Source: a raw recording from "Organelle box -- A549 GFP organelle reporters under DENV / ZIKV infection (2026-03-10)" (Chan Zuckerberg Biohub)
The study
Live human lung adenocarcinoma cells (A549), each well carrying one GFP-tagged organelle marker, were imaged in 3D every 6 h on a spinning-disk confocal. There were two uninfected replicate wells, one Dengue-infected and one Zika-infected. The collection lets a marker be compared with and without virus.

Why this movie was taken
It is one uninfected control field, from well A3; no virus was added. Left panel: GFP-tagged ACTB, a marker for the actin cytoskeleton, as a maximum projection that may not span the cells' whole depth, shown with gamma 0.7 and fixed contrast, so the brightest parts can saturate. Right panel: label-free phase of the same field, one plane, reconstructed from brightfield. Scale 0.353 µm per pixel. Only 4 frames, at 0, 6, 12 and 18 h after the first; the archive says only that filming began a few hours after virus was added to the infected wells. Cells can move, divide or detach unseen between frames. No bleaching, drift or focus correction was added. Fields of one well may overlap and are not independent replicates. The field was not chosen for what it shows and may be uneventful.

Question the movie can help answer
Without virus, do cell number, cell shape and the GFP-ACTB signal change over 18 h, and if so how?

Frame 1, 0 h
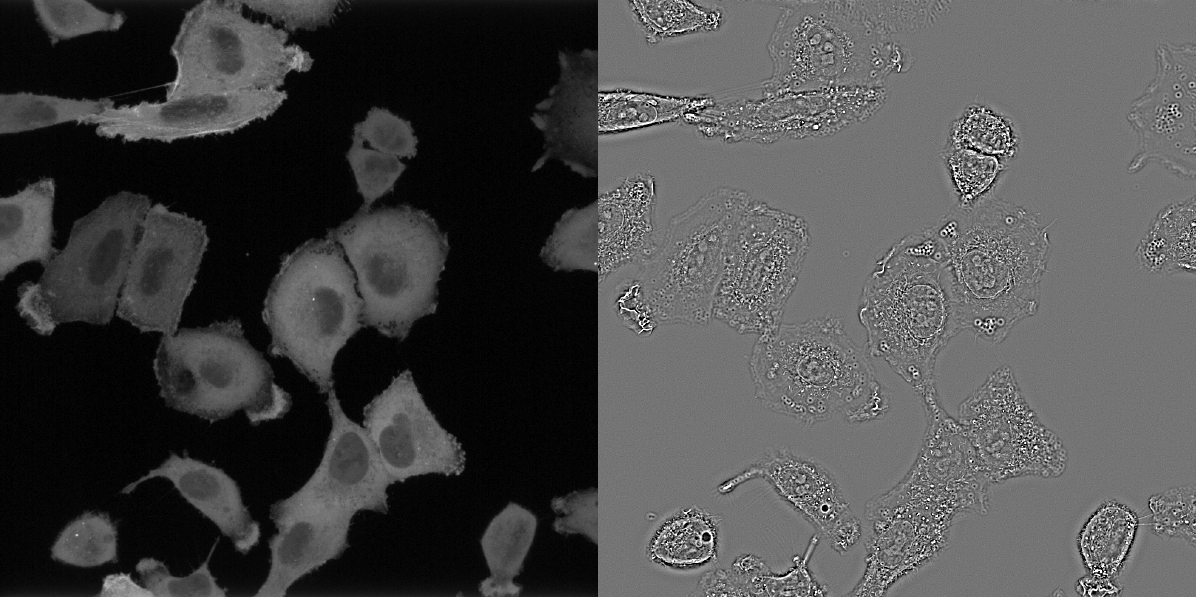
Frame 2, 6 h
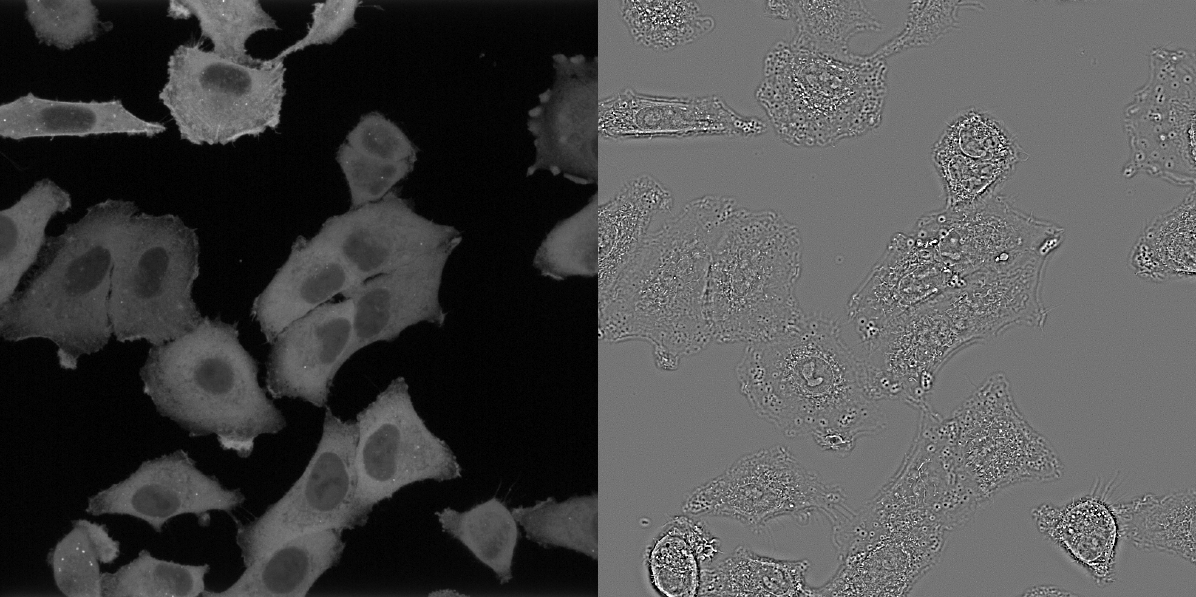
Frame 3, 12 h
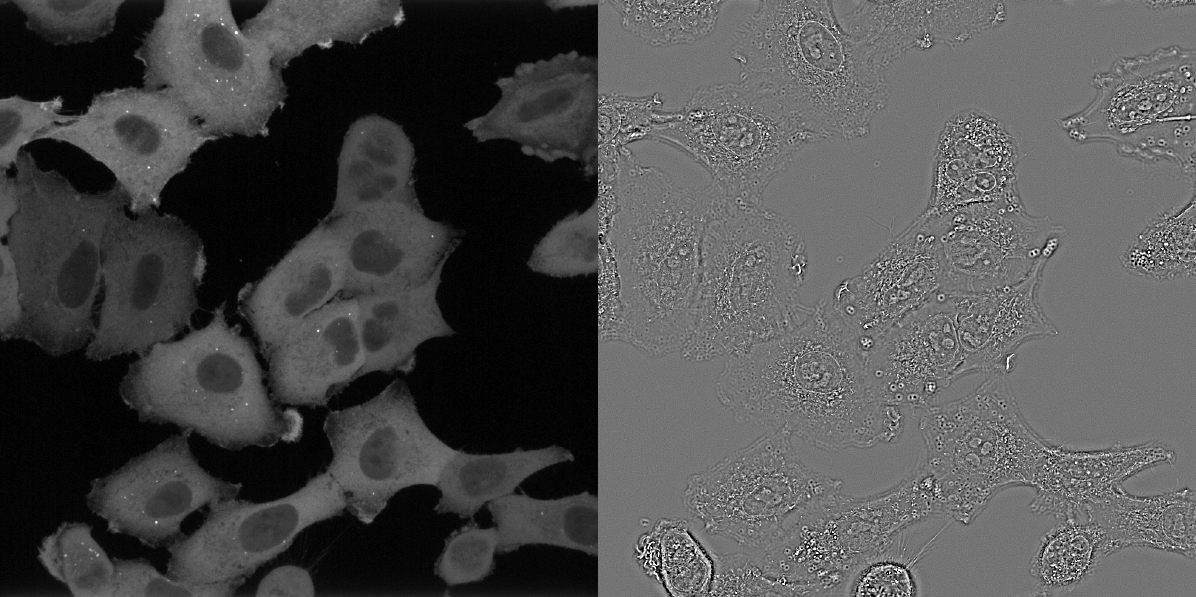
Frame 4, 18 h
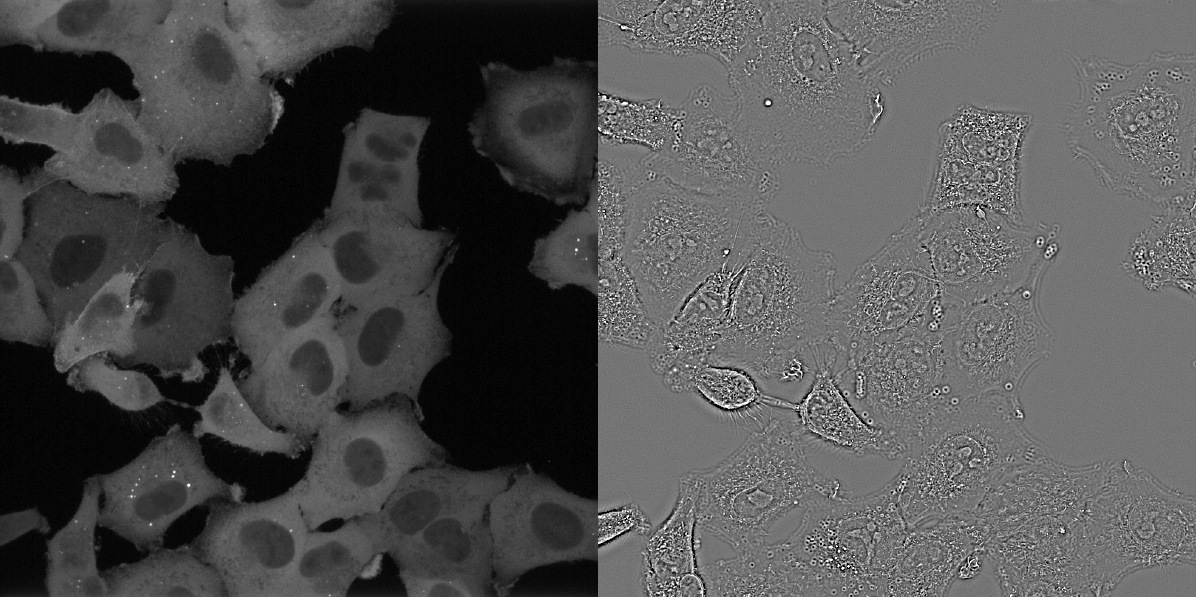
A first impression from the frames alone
Two apposed compact bodies come to look like one cell with several nuclear profiles. At 0 h two small, thick bodies are separated by a clear cleft. At 6 h the cleft has shrunk and extra GFP-poor profiles appear. At 12 h and 18 h a smooth, then four-cornered outline encloses about four or five nuclear profiles, with no visible border between them. Over these 18 h it neither separates nor dies, and it spreads and contacts the central group. Cytokinesis that regresses after a multipolar or mis-segregated division would fit: the border is lost and each fragment forms its own nucleus. Cell fusion, nuclear fragmentation, and two tightly joined cells with lobed nuclei also remain possible. This is the clearest departure from ordinary growth in an uninfected field. It also matters because multinucleated cells here could be mistaken for a virus effect in the infected wells.

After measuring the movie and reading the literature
Touching cell pair loses its visible border
In an uninfected lung-cancer culture, one pair of small touching cells flattens over 18 hours until no border can be seen between them, but these images cannot tell whether they joined into one cell or stayed two.

The question needs a membrane label or z-stack, a DNA label and dense filming. None is available, and the border test that could be run failed its negative control. So the appearance is confirmed in one object, and its meaning is undecided.

At 0 h a gap and a strong phase line divide two small thick bodies. The best straight dark phase line falls on that junction (70.5, z 7.7). It drops to 21.5 at 6 h and about 14 at 12 and 18 h, where no border can be placed. Meanwhile the object spreads from about 550 to 980 µm² (approximate) and its GFP-poor profiles become clearer. Their number is soft: 4-5 by eye at 12-18 h, 1-4 by threshold.

The best reading, at about 50%, is two cells with lobed nuclei whose border has become too faint. The two nuclear groups keep to their own halves. In one of three comparison pairs, in uninfected B3_15, a pair with lobed nuclei and hardly any border at 6 and 12 h is replaced at 18 h by separate cells of similar GFP level to the pair, next to dimmer ones; identity over the 6 h gap is inferred. Known neighbours in this field have faint seams too. One central cell shows two profiles at 12 h where a single oval nucleus lies at 18 h, so profiles need not be separate nuclei.

Several results go the other way. In A3_13 the fading border is still found at 18 h, more strongly than in this object. The junction with the cell below stays sharp in phase while none is seen between the nuclear groups. The outline loses its notches. Late cytokinesis regression or re-fusion therefore stays at about 30%. The third comparison pair (B3_0) is undecided. GFP was alike in both halves from 0 h and says nothing about mixing.

The line test cannot settle this: an apparently single cell scored higher than the object at 12-18 h, and a true telophase pair scored low. The maximum projection, gamma compression and single phase plane could hide a border, and overlap in depth could alter the apparent nuclear profiles. They did not create the object or its 0 h cleft. Six-hour gaps hide any division.

The record has no paper and does not mention this. The nearest paper opened, PMC4891019, filmed daughters fusing into a binucleated cell 7 h into cytokinesis after asbestos treatment. Nothing firm is left as new. Frequency, and the proposed confusion with a viral effect, were not tested; the practical caution is that a shared outline with several profiles is not proof of fusion in these images.

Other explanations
1. Late cytokinesis regression or sister re-fusion into one cell: about 30%. For: e, f and g above. Against: no mitosis, midbody or bridge seen; nuclear groups stay apart; equal GFP predates the change.
2. Fusion of unrelated cells: about 5%. No direct evidence.
3. One cell already joined at 0 h behind a deep furrow (division not finished): about 10%. The 0 h cleft is dark in GFP only at part of the junction; phase is one plane.
4. Nuclear fragmentation in a dying cell: about 3%. Against: it spreads and keeps smooth nuclear outlines.
5. Vacuoles rather than nuclei: about 2%. Several profiles have phase envelopes and nucleolus-like bodies.
Separate question, the nuclear form: a multipolar or mis-segregated division before filming could give the multi-part nuclei under any of the above; it is untested, as no division was filmed.

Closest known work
Nearest: PMC4891019 (passages opened). Chrysotile-treated RPE-1 and LC-HK2 cells filmed 12-24 h; an RPE-1 cell divided, and after 7 h in cytokinesis the daughters approached and fused into one binucleated cell. Same: two apposed bodies becoming one outline over hours. Differs: fibre-treated, division filmed, fusion followed, not A549. Left as new: only that a possible example occurs in untreated A549, unproven.
PMC3071733 (passages opened): treated HK2 lung cancer cells with multipolar mitoses; four daughters merging to two in telophase. Differs: treated, tubulin label.
PMC9957731 (passages opened): polyploid giant ovarian cancer cells with nuclear fragmentation and division without cytokinesis. Differs: organoids, DNA label.
PMC2669054 (not opened; abstract): multinucleation by division without cytokinesis in myxofibrosarcoma lines.
9 searches in all, 8 on this biology; none returned a paper on untreated A549 pairs like this.

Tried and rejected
Straight-line border score: finds the 0 h cleft here and the A3_13 clefts, but scores high in an apparently single cell and low in a true telophase pair; cannot decide 12-18 h. Hand-placed seam profiles: nuclei on both sides make a false bright ridge; quoted phase ranges are from short hand-placed lines of differing length. GFP equality: uninformative. Threshold counting of profiles: threshold-dependent. GFP matching of the B3_15 pair: supportive, not proof; one patch ('second pair 6h', sd 8.0 on 11.7) was misplaced and is not used. No multinucleated-cell count was made, so frequency and any comparison with infected wells are untested. A check's third strip was an infected field (DENV_10) and is not used.

